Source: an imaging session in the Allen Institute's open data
# A bystander neuron in motor cortex changes while the rewarded neuron stays quiet

One neuron in this mouse's motor cortex was wired to a water spout. The brighter it glowed, the faster the spout moved towards the mouth. The mouse earned 148 rewards in a row, even as the spout was made twelve times less sensitive to the cell. Yet the chosen neuron showed no clear sign of having learned anything. A slow brightening across the field, together with measurement noise, was enough to deliver the water.

The clearest change took place in a different neuron, which had no control over the spout. It was active when the mouse licked, and its response grew 2.6-fold, mostly within five minutes, while the mouse came to lick earlier but no faster than before. It belonged to a small set of cells that divided the trial between them: one rose as the spout approached, one took over as the tongue reached for it, and two paused while the mouse drank.

## The system and the experiment

The upper layers of motor cortex combine sensory input with signals about planned and ongoing movement, and their activity can be reshaped by reward. A brain-computer interface tests this directly, because the experimenter decides which cell matters. In other mice performing this kind of task, the conditioned neuron roughly doubled its activity within 40 trials, while most of its neighbours changed little (Daie and colleagues, 2026, bioRxiv preprint).

Here, 30 hand-picked cells were imaged 58 times a second, 150 micrometres deep in primary motor cortex, at the level of upper layer 2/3. The mouse was a five-month-old female, six days into water restriction. Her earlier training is not recorded. She came from a line carrying the gene-editing enzyme Cas9, but the records name neither the fluorescent sensor nor any edited gene. The cell types are therefore unknown, and fluorescence is assumed to report calcium and hence firing.

Three minutes of rest preceded 28 minutes of task. On each trial the spout withdrew 7 mm, and a tone sounded about 0.75 seconds later. The conditioned cell then had ten seconds to bring the spout back, at a speed set by how far its fluorescence exceeded a fixed threshold. Once the spout arrived, a lick released water. The next trial waited three seconds, and then for a brief lull in the conditioned cell's signal. There were 157 trials, of which only the last nine failed.

Signals were small, and the brain moved whenever the mouse licked. Responses below are percentages of each cell's slowly changing baseline, with the estimated effect of movement removed unless stated otherwise. Only four cells had large fluctuations of their own, with standard deviations of 5 to 8%. One more reached 4%, and the other 25, including the conditioned cell, stayed at about 3% or less.

## A licking cell strengthens its response within minutes

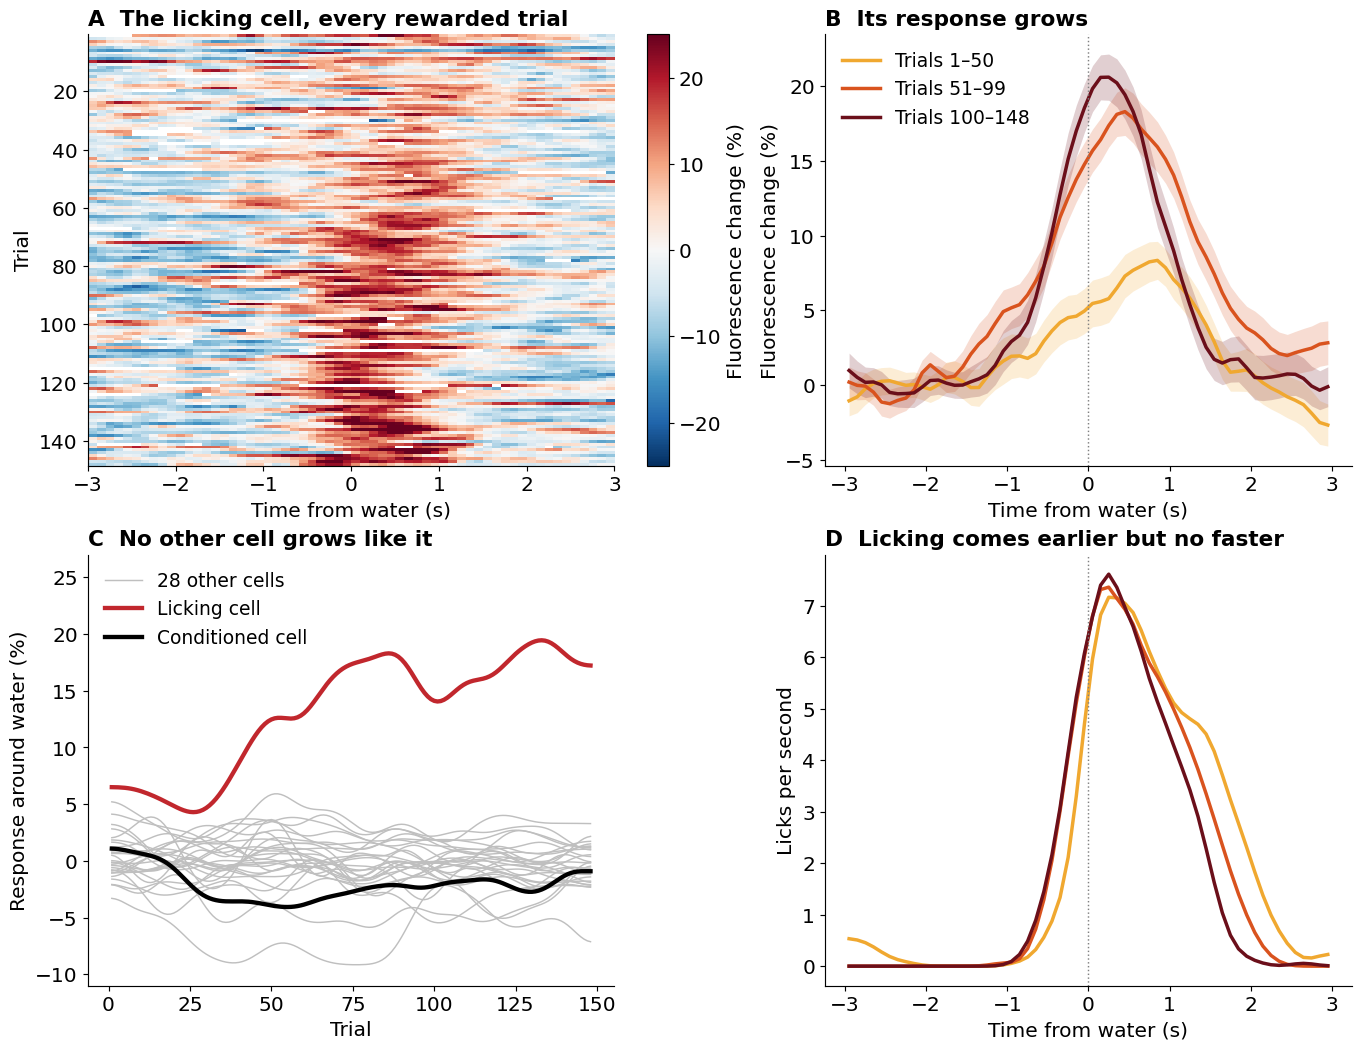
The most strongly modulated neuron, called here the licking cell, brightened as the mouse began to drink (panels A and B; shading in the figures shows standard errors). Its response, averaged from 0.3 seconds before water to one second after and measured from its level about two seconds before water, was 6.6% in the first third of rewarded trials, 16.1% in the second and 17.0% in the last. Each figure has a standard error of about one point. The response stayed near 5% for 40 trials, climbed between trials 40 and 70, and then remained high. That climb occupied minutes 7 to 12 of the task.

The response also peaked sooner, moving from 0.85 seconds after the first lick to 0.45 seconds after it. Its onset did not advance on the lick. Throughout the session it had reached about half its height by the time the tongue first touched the spout, so it starts before any water is tasted.

No other cell grew like this (panel C). The licking cell gained 10.4 percentage points, and the next largest gain was 2.3. When reward times were shifted at random 1,000 times, no cell ever changed by as much as 8 points.

The mouse's behaviour changed over the same period. Her tongue met the spout before it had fully arrived on 40% of early trials and 90% of late ones, helped by the spout's slower approach. Drinking bouts shortened by about 0.3 seconds, and stray bouts of licking between rewards fell from 24 in the first third to six in the rest. But her rhythm held at 6.6 to 6.7 licks per second, and the number of licks during the measured response barely moved, from 7.5 to 7.9 (panel D). The cell's response still doubled when only trials with early licking were compared, from 8.5 to 17.2%. It also doubled among trials of similar length, from 8 to 17%.

Nor did the cell simply become easier to see. Its fluctuations away from reward grew by only 18%, and they had been just as large at rest before the task began. Movement of the brain predicted almost none of its response, and the growth was the same without correction. A cell that was already capable of strong activity came to be recruited more strongly at one moment of the trial.

Water was not needed. On three of the final failed trials, the spout stopped just short and the mouse reached it with her tongue, receiving nothing. The cell responded with 20 to 24% in the following second, compared with 19% after the first lick of late rewarded trials. The handful of stray bouts at the idle spout after trial 50 evoked less, about 7% on average. These events are few, but they point to the act of reaching for water, or the expectation behind it, more than to tongue contact itself.

Neurons that encode licking are well known in the tongue and jaw region of motor cortex (Mayrhofer and colleagues, 2019, Neuron). One guess about this cell is that inputs active just before licking were strengthened by repeated pairing with reward, since a lick released every drop. Another is that the mouse adopted a new jaw, forelimb or postural movement that the cell had always encoded. Only tongue contacts were measured, so the session cannot separate these accounts.

## The conditioned cell earned water without a detectable effort

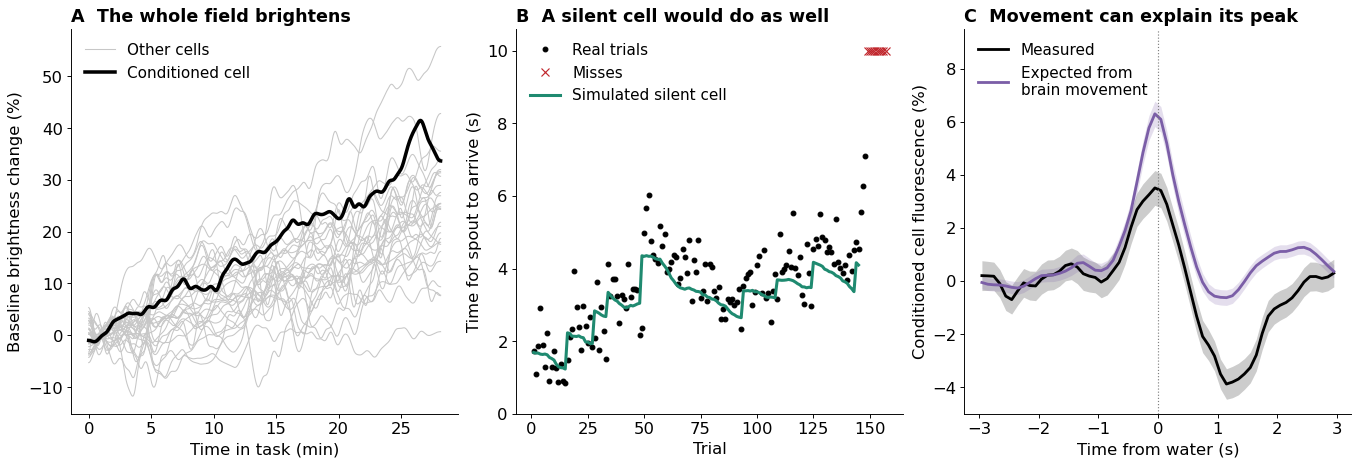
The conditioned cell was 38% brighter in the last two minutes than in the first two. Alone, that would look like learning. But the median cell brightened by 24%, with a range of 1 to 52% (panel A). The brightening was also under way before the task began: the median cell gained about 6% in the six minutes between rest and task, about the same pace as afterwards. Its cause is unknown, and a slow change in the optics or the tissue seems more likely than a change in firing.

Because the threshold stayed fixed, the conditioned cell drifted above it. Its signal exceeded threshold in 51% of images at rest, 69% at the start of the task and 99.8% at the end. The experimenter cut the gain, the spout speed per unit of fluorescence, twelvefold in eight steps. Each cut slowed the spout, and continued brightening tended to speed it up again (panel B). The median journey lengthened from 2.3 seconds in the first third to 4.2 in the last. The nine misses followed a further cut of roughly three- to fourfold, judging by the signal sent to the spout.

The cell did not turn on when it was needed. Its uncorrected fluorescence during trials differed from that before the spout withdrew by 0.1 ± 0.3%. About 86% of its variation from image to image, drift aside, was random noise. A simulated silent cell, given only the same baseline and noise, completed all 145 trials for which the gain was reliably known. It took 3.14 seconds on average, against 3.09 for the real trace in the same simulation. Real trials took somewhat longer, 3.46 seconds. With the drift removed, the real trace completed only 111.

Two observations lean the other way. The conditioned cell's brightening was the second largest of the 30, so a slow rise in its own activity on top of the drift cannot be excluded. Its real trace also beat time-shuffled versions of itself, although by only about 0.05 seconds per trial (p = 0.02). Its one obvious rise, a 3.5% peak as the spout arrived, was smaller than the 6.3% expected from brain movement alone (panel C).

In mice that learn this task, brief bursts produce most of the spout's travel in the final second (Daie and colleagues). Here, after the first 50 trials, that second contributed 27%, about what steady motion gives. The cell had been among the quietest even at rest, either because it rarely fired or because its sensor reported firing poorly. The probable reason for the lack of learning is that water arrived whatever this cell did, leaving reward no particular pattern of firing to reinforce. From the mouse's side, the session resembled simple conditioning, in which a tone and an approaching object predict a drink.

## An approach cell rises as the spout comes near

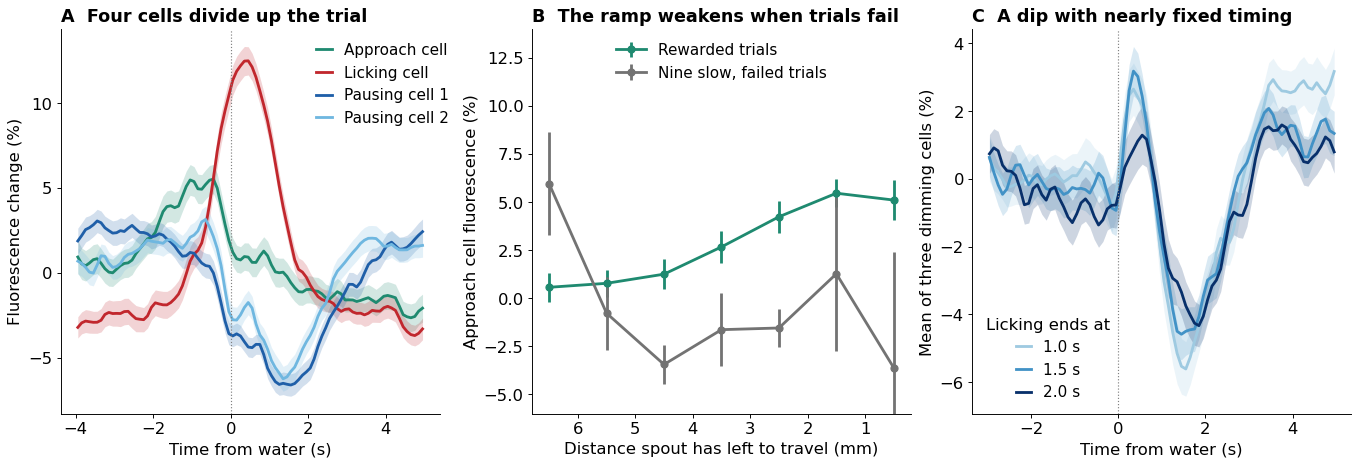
A second neuron was most active before the licking cell (panel A). Its fluorescence climbed from 0.6% over the spout's first millimetre to 5.5% with one to two millimetres left (panel B). It peaked about half a second before water and fell as licking began. With time since the tone held constant, the cell gained about one percentage point per millimetre. But a nearer spout also meant an imminent lick, and with time to the first lick held constant the gain was only 0.2 points (95% interval −0.6 to 0.9). The ramp may therefore reflect preparation to lick as much as distance.

This approach cell was not a gauge of spout position. It was quiet while the spout sat at the mouth after drinking. It was brighter near than far on only 69% of trials, and position predicted about 1% of its moment-to-moment variation in held-out trials. Of seven failed trials in which the spout crept close enough for comparison, only the first produced a ramp.

The cell also responded when the spout withdrew, more strongly than any other. That response faded from 6.2% in the first third of the session to about 3% afterwards (p < 0.01 for the trend), with much of the fall in the first 15 trials. The licking cell, too, responded to withdrawal at first, and its response faded from 4.4% in the first third to 0.5% in the last. Thus the same neuron lost one response while its response to licking grew, which argues against a general rise in its excitability.

A cell active during both approach and withdrawal could be receiving whisker input from the moving spout. It could also be tied to the mouse's own orienting or preparatory movements, which would explain its unreliability and its fading as withdrawal became familiar. Both are guesses.

## Two cells pause for drinking

The other two strongly active neurons did the opposite of the licking cell. They dimmed by 8.9% and 7.7% from their levels before the drink, reaching their troughs about 1.5 seconds after water, and they did so on 89% and 83% of rewarded trials. Both were halfway down by about the time water was delivered, although without correction for movement the first got there half a second later. Their decline therefore seems to begin with the action, too early to be a consequence of swallowing. To dim like this, they presumably fire steadily while the mouse waits.

The first pausing cell was the slower to recover. About three seconds after water, just before the earliest withdrawals of the spout, it was still 1.8% below its average, compared with 2.9% above after long waits. Slow recovery of firing, or of the sensor, is enough to explain this. The pause did not last into the next approach: by the tone, the cell stood about 2% above average after short and long waits alike. The licking cell also started each trial afresh. Once its growth was allowed for, its response depended neither on the preceding gap (rank correlation 0.11) nor on its previous response (0.07).

Local inhibition recruited during licking is a plausible source of the pauses, as is withdrawal of an input that sustains these cells during waiting. Nothing here shows that the licking cell itself inhibits them.

## The task separates two cells that are active together at rest

At rest, the licking cell and the approach cell tended to brighten together, with a correlation of 0.45 (95% interval 0.35 to 0.59). During the task this fell to 0.18 (0.13 to 0.24). It was still only 0.25 with the drinking periods left out. Three minutes of rest alone would have suggested that they belong to one group, yet in the task their peaks fell nearly a second apart. They may share an input related to movement or arousal, with other inputs distinguishing them once the trial imposes an order on behaviour.

The licking cell and the first pausing cell tended to oppose each other. Their correlation was −0.39 across the task, −0.28 outside drinking and −0.22 at rest. This hints that the task draws on an existing antagonism between a cell active during action and one active during waiting. It is only a hint, because without correction for movement the three values were −0.16, −0.07 and −0.07, and the second pausing cell showed no such opposition outside drinking.

## A late dimming spreads across the field and may be vascular

Between one and two seconds after water, 17 of the 30 cells were dimmer than chance allows, and three were brighter. The conditioned cell was among those that dimmed. Across the 26 weakly active cells the dip averaged 1.4%. In three cells chosen for their particularly clear pattern, a 2% rise at 0.35 seconds gave way to a 4.7% trough at 1.55 seconds (panel C of the figure above).

In those three cells the dip ran largely on its own clock. When licking lasted a full second longer, their recovery came only 0.2 seconds later, although across all 26 it came about half a second later. Its size in the three stayed near 4% through the session, unlike the licking cell's growing response.

A wave of inhibition after reward could produce it. So could blood: dilating vessels block light, and even activity-independent fluorescent proteins show behaviour-related signals for this reason (Yogesh and colleagues, 2025, eLife). The delay, the small size and the spread to otherwise quiet cells make a vascular shadow a reasonable guess, though vessels were not measured. Such a shadow could also deepen the late part of the two pauses, but would not readily explain their early onset.

## The largest apparent cell groups come from tissue movement

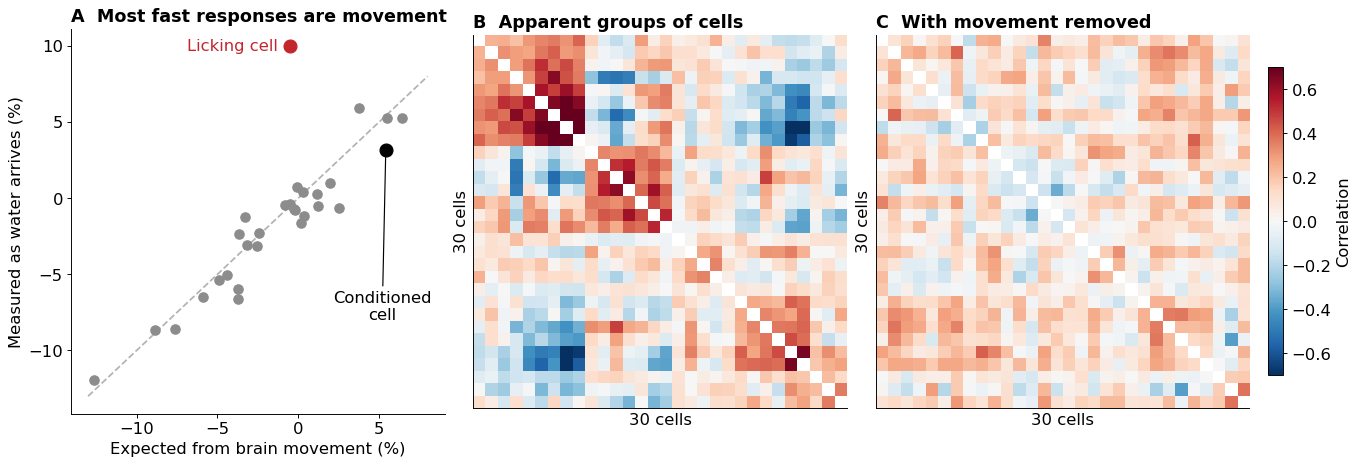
As the mouse began to drink, the brain slid sideways by roughly four micrometres. Some cells moved further into their measuring windows and brightened, while others moved out and dimmed. The microscope's frequent recentring of those windows revealed how each cell responded to a small shift. That sensitivity, together with sensitivity to depth, predicted the apparent responses at the moment of reward with a correlation of 0.86 across cells (panel A). The licking cell was the conspicuous exception.

Movement accounted for about half of all the slow fluctuation in the field. It also created convincing groups of cells that rose together and opposed one another (panel B), and the pattern was nearly the same at rest. With movement removed, the number of pairs correlated beyond ±0.3 fell from 110 to 18 out of 435 (panel C). The correction could remove some real activity that accompanies movement, but these groups give no good evidence of neural assemblies.

After correction, no cell was detectably excited by the tone. Two cells responded to no task event at all, including one whose uncorrected 12% dip at reward had looked like the strongest inhibition in the field. Most of the remainder changed by a few percent, too little to distinguish their own firing from surrounding fibres, blood or leftover movement.

## What this session adds

In this one mouse, a nearly perfect score concealed a conditioned neuron with no clear control over its task. The active cells followed the events that mattered to the animal: the spout leaving, the spout approaching, and the drink. Within that sequence, one cell's response to licking grew 2.6-fold in under half an hour, while responses to the departing spout fell by about half in the approach cell and almost vanished in the licking cell. These are single cells from a hand-picked sample, so they do not tell how common such changes are. They do show that a large, selective change in a motor cortical neuron's activity can arise within minutes in a cell whose activity was never the stated condition for reward.

